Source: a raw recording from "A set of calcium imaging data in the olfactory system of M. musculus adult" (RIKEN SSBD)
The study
The authors use in vivo two-photon GCaMP imaging in adult mice at several stages of the olfactory system (sensory neuron cell bodies, their axon terminals in glomeruli, mitral/tufted cell dendrites and cell bodies) to compare activity during nasal airflow and during odors at several dilutions.

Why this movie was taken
It is one of many recordings, not chosen for what it shows, and may be uneventful. It films olfactory bulb glomeruli; that the signal is from mitral/tufted cell dendrites is inferred. GCaMP variant is not recorded. The stimulus is an increase in nasal airflow (rates unknown) under artificial sniffing, one cycle per 0.6 s (inferred). Stimulus times are not recorded; onset near 43 s is inferred from signal timing in sampled trials of the series. Both panels show the same 481 x 24 µm strip, 0.66 µm per pixel. Top: gray fluorescence, lightly smoothed. Bottom: dF/F against the mean of 36-41 s, 4 µm blur: black no change, red +30%, yellow +80%, white +150% or more, blue -25%, cyan -50%. 256 frames, 0.109 s apart, each the mean of 3 scans, cover 36.0-63.9 s of a 70 s recording. No motion or bleaching correction, so drift or focus shifts can mimic changes; detector offset is not subtracted.

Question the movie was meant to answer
Does glomerular calcium signal change when nasal airflow is increased, and if so where, when and in which direction?

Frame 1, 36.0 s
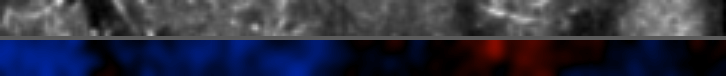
Mitral and tufted cells, the output neurons of the olfactory bulb, probably supply this GCaMP signal through the dendritic tufts they send into glomeruli. In mice, each glomerulus gathers axons from sensory neurons expressing one odorant receptor type. Those axons release glutamate onto the tufts, while periglomerular and short-axon cells inhibit both the axon terminals and the tufts. Calcium here therefore reflects excitation minus inhibition. Airflow alone can drive the pathway, because many olfactory sensory neurons are also mechanosensitive, and stronger flow may carry more ambient odor. The experiment asks whether increased airflow, expected near 43 s, excites, suppresses or spares each glomerulus.

The strip crosses several patches of textured neuropil, probably neighbouring glomeruli, with bright thin processes that look like dendrites. The dark gaps between them are probably vessels or unlabelled juxtaglomerular cells.

The circuit is still in its pre-stimulus state, but it is not silent or uniform. Calcium in most of the left half sits modestly below its own 36–41 s average, while the tissue around the bright dendrite-like process right of centre sits slightly above. Spontaneous activity or different phases of the 0.6 s sniff cycle could cause this; one frame cannot separate these from focus drift.

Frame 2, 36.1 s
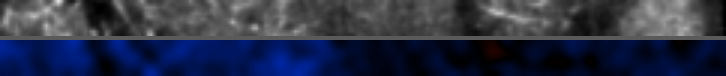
The glomeruli are still at rest before the stimulus, and no response has begun. Around the bright dendrite-like process, the small excess noted earlier, about +6%, has gone within 0.11 s, leaving this region near its own average. The falling side of a small calcium transient in the tufts could do this as the dendrites pump calcium out; the change is small enough for a fast GCaMP to follow in one frame. Noise could also contribute. The process has not moved sideways, so lateral tissue movement is not needed, although a slight change of focus cannot be excluded.

The left-hand neuropil stays about 10% below its average in both frames, so its deficit is not single-frame flicker. It could be a low phase of sniff-locked input or a slower drift in tuft calcium or focus; following it through a full 0.6 s cycle would help tell these apart.

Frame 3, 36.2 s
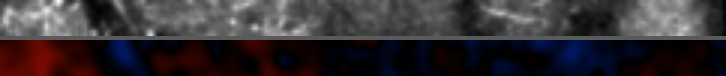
The left-hand glomerular neuropil has swung from below its average to above it within 0.11 s, most strongly in the leftmost patch, which goes from about −9% to +10%. The textured tissue beyond the dark gap recovers from about −10% to just above its average, and the right half hardly changes. This quick reversal argues against the slow drift I offered earlier for the left-hand deficit. Airflow is not yet expected to increase, so the likeliest cause is a sniff-locked burst of sensory input: glutamate from the axon terminals would depolarize the tufts and open calcium channels, and GCaMP can brighten this quickly. Glomeruli differ in airflow sensitivity or sniff phase, which could explain the uneven rise.

Tissue movement remains possible but has less support. The fine processes look brighter without shifting sideways, and the dark gap itself barely changes. The thin process along the gap's edge is still below its average, which may mean that it lags its neighbours. A repeat every 0.6 s would favour sniff-linked input, though a focus change locked to airflow could share that rhythm.

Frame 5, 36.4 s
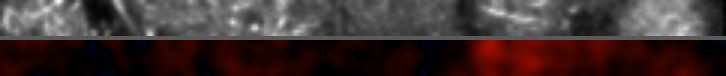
The excess over baseline has passed from the left-hand glomerular neuropil to the right within about 0.2 s. It first spread to most of the strip while the leftmost patch stayed near +12%. The left then fell almost to baseline as the tissue around the bright dendrite-like process reached about +13% on average, and nearly +20% in its brightest parts, with a weaker rise in the far-right patch. The right half therefore does change, so my earlier explanation of the uneven rise by differing airflow sensitivity needs timing added.

Glomeruli in other recordings can respond at different phases of the sniff, so sensory input probably reaches the right-hand tufts later. The left lost about 9 percentage points in 0.1 s, which is brisk but within reach of a fast GCaMP once the input burst ends. The smaller rise in the dim gap beside the dendrite probably reflects light from nearby active processes. Tissue tilting through focus is a weaker alternative, because the fine structures hold their positions. With less than one 0.6 s cycle seen, the rhythm is not settled, and this precedes the expected airflow increase.

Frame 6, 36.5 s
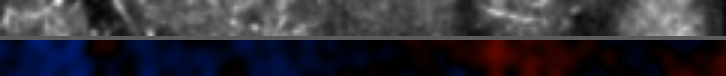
The left-hand glomerular neuropil has returned below its average, by about 5–10%, while tissue around the bright dendrite-like process keeps a smaller excess. This closely resembles the pattern at 36.0 s, almost one 0.6 s sniff cycle ago, so the low, high, low sequence on the left is what a sniff-locked rhythm would give. If sensory input drives it, the tufts are nearing the trough between bursts, with calcium being pumped out and perhaps periglomerular inhibition limiting release from the axon terminals. One cycle cannot establish a rhythm.

Sniff-locked calcium is now the better explanation for the left. Its neuropil fell by nearly 20 percentage points in about 0.2 s, a fall a fast GCaMP can follow, while the dark gap stayed at its average and the fine processes kept their places. A small change of focus is not excluded. The right-hand tufts fall later, consistent with a later input. These pre-stimulus swings set the background that any airflow response must exceed.

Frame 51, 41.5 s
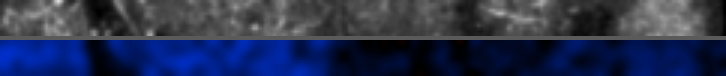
The glomeruli are still cycling around a resting state, with no sustained airflow response yet. Over about eight cycles the order repeats every 0.60 s: the leftmost patch swings about ±12% and peaks first, and tissue around the bright dendrite-like process follows about 0.15 s later with about half that swing. This fits the sniff period, with sensory input probably reaching different tufts at different phases. Sniff-locked GCaMP signals without odor are known in mitral and tufted cells [PMC7378796].

The left-hand excess and deficit stop sharply at neuropil borders, as expected if each glomerulus follows its own input. Across the leftmost patch the swing is nearly even over bright processes and the neuropil between them, and the dark gap changes by only about 1%, in step with its neighbours. Movement therefore explains little of the rhythm, although small focus changes remain possible.

Since about 40 s, the tufts beyond the gap and around the right-hand dendrite have sagged by about 3–6% averaged over a sniff, and the far-right patch is also slightly low. The leftmost trough, near −15%, is scarcely deeper than before. Weaker tonic drive or slight focus drift could explain the sag; it is not clear suppression.

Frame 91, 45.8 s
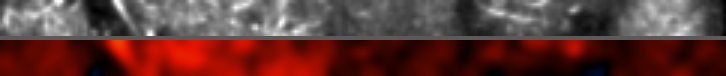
A strong glomerular excitation began at about 43.4 s, when an airflow response was expected, and is already declining. The tufts beyond the dark gap rose from baseline to nearly +50% on average within about 0.3 s, with hot spots above +60%. The right-hand tufts reached the same height about 0.1 s later. The dim neuropil and far-right patch rose to about +20–30%, and the leftmost patch to +27%. Through the first two sniffs the strongest tufts stayed above +20% even in their troughs, so calcium rode on a raised floor instead of returning to rest. By 45.7 s the sniff peaks beyond the gap had fallen to about +30% and their troughs to +8%. The leftmost patch already dips below its average again.

Stronger flow probably drives mechanosensitive sensory neurons harder, or carries more ambient odor, so that glutamate release outpaces calcium clearance between sniffs. In rats, nasal flow rate alone alters mitral and tufted cell firing in deodorized air [PMC3027679]. The brief, smaller leftmost gain could mean less sensitive input or stronger inhibition. The 0.15–0.2 s lag of the right-hand tufts persists, so the added drive keeps their place in the sniff. Movement explains this poorly: structures hold their places and the dark gap rises by only a few percent.

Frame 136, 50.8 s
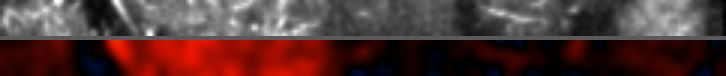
The airflow response persists about 7 s after its onset, as a renewed burst of excitation each sniff on a falling floor. Tufts beyond the dark gap now peak near +22%, down from about +29% at 46 s, then fall almost to baseline in roughly 0.3 s. Their trough remains above the resting −10%. The sniff swing, a little over 20 percentage points, has hardly shrunk; what has faded is the raised calcium between sniffs. Clearance therefore keeps up with glutamate-driven calcium entry better than at the onset; slight adaptation of sensory neurons or stronger periglomerular inhibition could explain the lower floor.

Excitation ends abruptly where the neuropil becomes dimmer, consistent with a glomerular border separating different receptor inputs. The dim neuropil, which rose to about +14% with the sniff near 46 s, is back near baseline. Right-hand tufts peak about 0.15–0.2 s after the leftmost ones. Their peaks have fallen from about +22% to +12–15% and they now dip slightly below average between sniffs. The leftmost tufts swing between about +7% and −12%, essentially their resting range. Structures keep their shapes, making drift an unlikely cause of this selective response.

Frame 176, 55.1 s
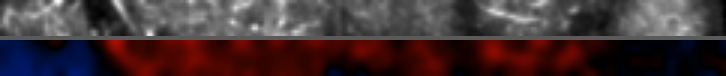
The excitation of the tufts beyond the dark gap is waning slowly but has not ended. Each sniff still raises their calcium, now to about +17% compared with +22% at 50.8 s. The trough dips slightly below average while staying above the resting −10%. The peak-to-trough swing is still about 20 percentage points, as it was earlier in the response. The loss is therefore mainly in the elevation that outlasts each sniff, and the phasic burst of input is largely preserved. Adaptation of the sensory neurons' tonic firing, a slow build-up of periglomerular inhibition or a gradual loss of residual calcium could all do this. In another study with repeated odor, bulb output adapted while its sensory input stayed relatively stable [PMC8474650].

The leftmost tufts peak first, near +7%, and fall to about −15%. Their average has sagged to roughly 4–5% below rest, so they show no net gain and perhaps a slight loss. Tufts around the right-hand dendrite peak last, near +10–13%, then dip to about −3%. General bleaching would not explain the selective loss well, because the dim neuropil stays at or slightly above baseline, though slow focus drift could contribute.

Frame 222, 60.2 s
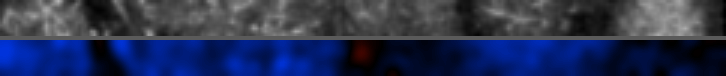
The airflow response ended at about 55.6 s. Over the next two sniffs the peaks beyond the dark gap fell from +17% to +8% and then +1%, and tuft calcium sank below rest. The deficit was deepest near 58 s, about −11% averaged over a sniff, with troughs near −18%. At 60.2 s these tufts still only approach baseline before falling to about −16%. The process at the gap's edge, high all cycle at 45.8 s, now stays near −12%, as do the tufts around the right-hand dendrite, whose sniff swing has roughly halved. Airflow has probably returned to its lower rate, leaving sensory neurons adapted or their terminals inhibited, so each sniff releases less glutamate.

The leftmost tufts still swing almost as widely as at rest, but from near baseline to about −23%. Their drop, near 15% on average at its worst, is not simply recovery from excitation; lateral inhibition through short-axon cells could contribute. However, the fine texture beyond the gap also departs from its resting appearance at 56–57 s, more than it did during the response, so a small local focus shift probably contributes. The dim and far-right patches fall only about 3–5%, which argues against uniform bleaching. One small spot in the dim neuropil stays near +5–10% all cycle, perhaps a process now in focus.

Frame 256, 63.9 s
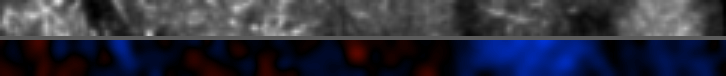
The bulb output dendrites keep a resting-like sniff rhythm, with only partial recovery from the post-airflow dip. Much of the brightening since 60.2 s is sniff phase: the leftmost tufts climb from about −20% to just above average within 0.2 s, and those beyond the dark gap from about −14% to baseline. Both groups now peak slightly higher than at 60.2 s, though below their early resting peaks. Averaged over a sniff they are still about 7–9% low. Adapted sensory neurons or inhibited terminals may be slowly regaining glutamate release.

Right-hand tufts stay below average all cycle and lag: they come nearest baseline about 0.1–0.2 s after the left peaks, and are lowest as it rises again. Their deficit, about −10%, and that of the gap-edge process have hardly recovered and could reflect weaker input. Local focus drift is as likely, because the tissue's fine texture has not fully regained its resting appearance. The persistent spot in the dim neuropil favours a process shifted into focus over retained calcium.

Overall, the clearest airflow effect was reversible excitation, strongest beyond the gap and around the right-hand dendrite; suppression remains uncertain.

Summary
Sensory axons release glutamate onto mitral and tufted cell dendrites, probably the GCaMP source here, while periglomerular and short-axon cells restrain them. Before stimulation, calcium swung every 0.60 s, the sniff period, by about ±12% in the leftmost tufts and ±9% beyond the dark gap, with a slow sag near 40–41.5 s.

At about 43.4 s the tufts beyond the gap jumped within 0.2–0.3 s to nearly +50% on average, with hot spots above +60%. Right-hand tufts reached the same height about 0.1 s later; the other patches rose by about 20–30%. Through the first two sniffs, calcium in the strongest tufts stayed near or above +20% between bursts, so entry outpaced clearance. This raised floor then decayed while the sniff swing beyond the gap stayed near 20 percentage points. Peaks there fell to about +22% at 50.8 s and +17% at 55.0 s. At about 55.6 s excitation ended within about two sniffs, probably because airflow fell, and signal went below rest. The deficit beyond the gap was deepest near 58 s, about −11% per sniff average, and had only partly recovered, to about −7%, by 63.9 s. Right-hand tufts stayed near −10%.

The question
Largely answered for this trial. Calcium rose from about 43.4 to 55.6 s, most strongly and lastingly beyond the dark gap. Right-hand tufts matched that initial rise but then fell faster. The dim and far-right patches rose for several seconds, and the leftmost tufts gained mainly in the first two or three sniffs. No region was clearly suppressed during the response; the leftmost average sagged by only a few percent late on. The fall below rest afterwards could be after-suppression, but the tissue's fine texture changed at about 56–57 s, so a small focus shift probably contributes. Airflow as the cause is inferred, since its times are not recorded. Sideways movement stayed around 0.1 µm or less, which argues against lateral movement as the cause of the rise. In an amyl acetate trial of the same field, the dim neuropil rose to about +80% while the tufts beyond the gap hardly changed. The dim neuropil therefore behaves as a separate glomerulus, and the pattern seen here is stimulus-specific.

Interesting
1. The response started with a large tonic rise that faded while each sniff still evoked a similar burst. Sensory neurons may adapt, presynaptic inhibition may build up, or the bulb itself may adapt, as its output does to repeated odor in another study [PMC8474650]. The decline is clear, its mechanism unknown. Imaging axon terminals during the same step, with and without GABA-B blockade, could separate these.

2. Calcium signal fell below rest after the response and recovered only partly. Adapted input, lingering inhibition or an afterhyperpolarization could explain this. I am only moderately sure that it is neural, because focus may have shifted at the same time; no comparable fall beyond the gap followed the amyl acetate trial. A calcium-insensitive red marker and varied step durations would test it.

3. Right-hand tufts peaked about 0.15–0.2 s after the leftmost ones, at rest and during the response. Receptor inputs may differ in sniff latency, or local inhibition may delay some tufts. I am sure of the lag and fairly sure that it is neural, since the swing is spatially even and nothing shifts sideways with the sniff. Changing the sniff rate and blocking glutamate receptors would test it.

